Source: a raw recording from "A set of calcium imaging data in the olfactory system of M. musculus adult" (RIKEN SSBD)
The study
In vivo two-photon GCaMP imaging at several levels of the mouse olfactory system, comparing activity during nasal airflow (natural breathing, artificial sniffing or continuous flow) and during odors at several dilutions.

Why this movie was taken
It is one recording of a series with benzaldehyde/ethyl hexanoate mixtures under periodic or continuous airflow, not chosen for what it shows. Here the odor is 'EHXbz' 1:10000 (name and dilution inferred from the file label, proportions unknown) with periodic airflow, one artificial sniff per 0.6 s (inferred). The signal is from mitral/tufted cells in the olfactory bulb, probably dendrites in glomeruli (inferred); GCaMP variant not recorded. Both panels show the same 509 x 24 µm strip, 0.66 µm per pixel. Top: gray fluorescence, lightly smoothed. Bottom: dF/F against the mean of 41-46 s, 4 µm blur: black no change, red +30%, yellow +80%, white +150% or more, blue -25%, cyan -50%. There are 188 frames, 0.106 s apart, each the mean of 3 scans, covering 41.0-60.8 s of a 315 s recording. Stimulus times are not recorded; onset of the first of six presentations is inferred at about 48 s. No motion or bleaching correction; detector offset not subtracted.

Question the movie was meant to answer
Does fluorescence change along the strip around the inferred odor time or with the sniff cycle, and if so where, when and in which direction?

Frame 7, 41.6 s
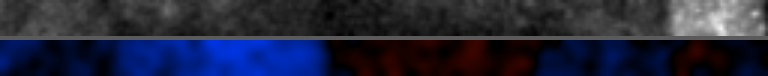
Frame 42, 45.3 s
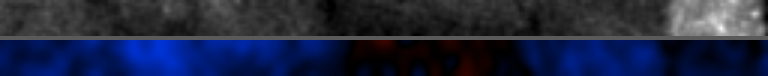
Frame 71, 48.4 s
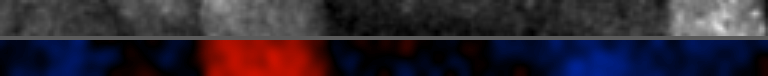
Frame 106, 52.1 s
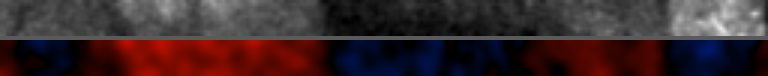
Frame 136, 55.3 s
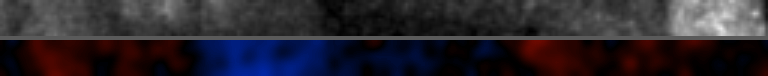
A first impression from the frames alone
A dim region nearly silent to airflow gives two late odor pulses of about equal size. At 49.5 and 50.0 s the whole dim stretch is raised, with a sharp edge at the leader. The notes put both peaks near 25%, about 0.3 s after the early responders. The far end falls from almost 90% to about 45% and the brightest segment from about 55% to 35% between pulses, but the middle does not weaken. It is therefore not a scaled, delayed copy or scattered light from the bright responders. Late, non-adapting input or release from early inhibition could explain it. Because the detector offset was not subtracted, the true fractional change in this dim region may be larger than shown.

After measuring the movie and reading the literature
Dim bulb region answers odor late, twice equally
In three of three recordings from a mouse's olfactory bulb, a dim patch of output-cell signal brightened about a third of a second after its early neighbours, but only in one of the three was its second brightening clearly less weakened than theirs.

The key test came out mixed: the middle stretch is late in 3 of 3 movies, but resists weakening more clearly than early domains in 1 of 3. Both other movies used continuous airflow and gave small middle responses (6-9%), so they test it weakly; repeated trials could not be tested.

In the main movie the pulses are real: +23% and +24% against a baseline SD of 1.8%, uniform from 235 to 330 µm with sharp edges, trailing the far end by 0.30 and 0.27 s. The second peak is 1.05 of the first, against 0.54 (far end) and 0.61 (brightest). Removing residual calcium leaves 0.89-1.01 against 0.39-0.52.

Processing could affect this. Each frame averages three scans (0.106 s), so delays are only two to three frames. Simulated equal pulses sampled this way give ratios of 0.89-1.22: the middle fits equal drive, while halving in early domains is not a sampling effect. Spatial blur cannot supply the delay: simultaneous bleed from all other domains fails. The percentage is reduced by unsubtracted background; above display black it is about +120%, true offset unknown. One excerpt with one presentation hides trial variation.

'Nearly silent to airflow' is wrong. The middle follows sniffs weakly but reproducibly (R2 0.73 and 0.66) at about 255 deg, far from its neighbours' phase. Its odor pulses fall near that phase, as do those of two other domains, but the brightest segment's are 48-90 deg early. Phase matching is therefore not general.

Continuous airflow keeps the delay (0.24-0.36 s), so it needs no sniff oscillation. The ratio contrast becomes inconclusive for the same mixture label and reverses against the far end for BZehx.

The best reading is a separate, late, weak glomerular domain. Why it is late is untested. A late low-passed drive from early domains explains 83-85% of its variance in the main movie, but misses peak heights. Release from inhibition lacks a preceding dip, and the neighbour's suppression tracks the early responders; a dip near the dark floor could be missed. Motion and detector undershoot are unlikely; axial movement was not testable.

PMC8059884 already reports strong glomeruli adapting while weak ones are slowly recruited, with varied latencies. What remains new is one two-pulse example with its clean-air phase, and the probable source paper, which could not be read, may plot it.

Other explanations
1. Release from early inhibition. For: late onset; a neighbouring domain (pixels 115-190, about 76-126 µm) is suppressed. Against: that suppression, sniff template removed, peaks at 49.15 and 49.68 s with the early responders, and no dip precedes the middle's pulses (residual 0 to +0.01 at 48.94-49.15 s). A dip near the dark floor could be hidden. About 25% as contributor.
2. Late, low-passed excitation from early responders, residual filling in for adaptation. For: R2 0.79-0.85 from the far end in three movies, slow tail. Against: peak heights missed; BZehx has a larger far end (1.09) but smaller middle (0.09), though odor and flow differ. About 25% as partial explanation.
3. Scatter, blur or out-of-focus early domains: instantaneous bleed fails. Out-of-focus dendrites of late cells cannot be tested. 5-10%.
4. Detector undershoot: rhythm amplitude in display units grows away from the leader (0.006 at 223 µm, 0.013 at 302 µm), no undershoot when early domains are brightest. Under 5%.
5. Motion: lateral shift in the brightest segment at most 1 px (0.66 µm); registration in the dim region unreliable; axial shift untestable. About 5%.
6. Trial variation behind the pulse-ratio contrast: cannot be estimated from one trial per condition; the ranges given contain baseline noise only. About 65% that the contrast is not a stable property.

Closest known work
Nearest: PMC8059884 (opened): glutamate and calcium imaging of mitral/tufted tufts. Glomeruli differ in latency; successive inhalations give adapting or facilitating signals; higher concentration makes strongly responsive glomeruli adapt and recruits slowly increasing responses in weakly responsive ones. Same: strong adapt, weak do not, in one field. Differs: longer presentations, not two pulses of a mixture. Left as new: one example with two pulses, plus its clean-air phase.
PMC6597857 (opened): wide range of inhalation-linked latencies. Differs: 0.25 Hz inhalation, chosen to minimise adaptation.
PMC12236928 (opened): later glomeruli respond more weakly. Differs: no pulse-to-pulse ratio in passages read; much shorter latencies.
PMC7378796 (opened): sniff-locking with varied phase. Differs: passages read do not relate adaptation to phase.
PMC8578712 and PMC3243692: search abstracts only, not opened.

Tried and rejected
Pure-lag copy; low-passed copy as complete explanation; instantaneous bleed; undershoot; frame sampling as cause of the early domains' halving; lateral motion (a check failed with a software error). Came out against the claim: pulse-ratio contrast not clear in 2 of 2 other movies; 'silent to airflow'; phase matching in every domain (brightest fails). Not possible: other presentations, other dilutions, depth, measured detector offset. The free-frequency phase fit was replaced by fits at the fixed 0.598 s period.

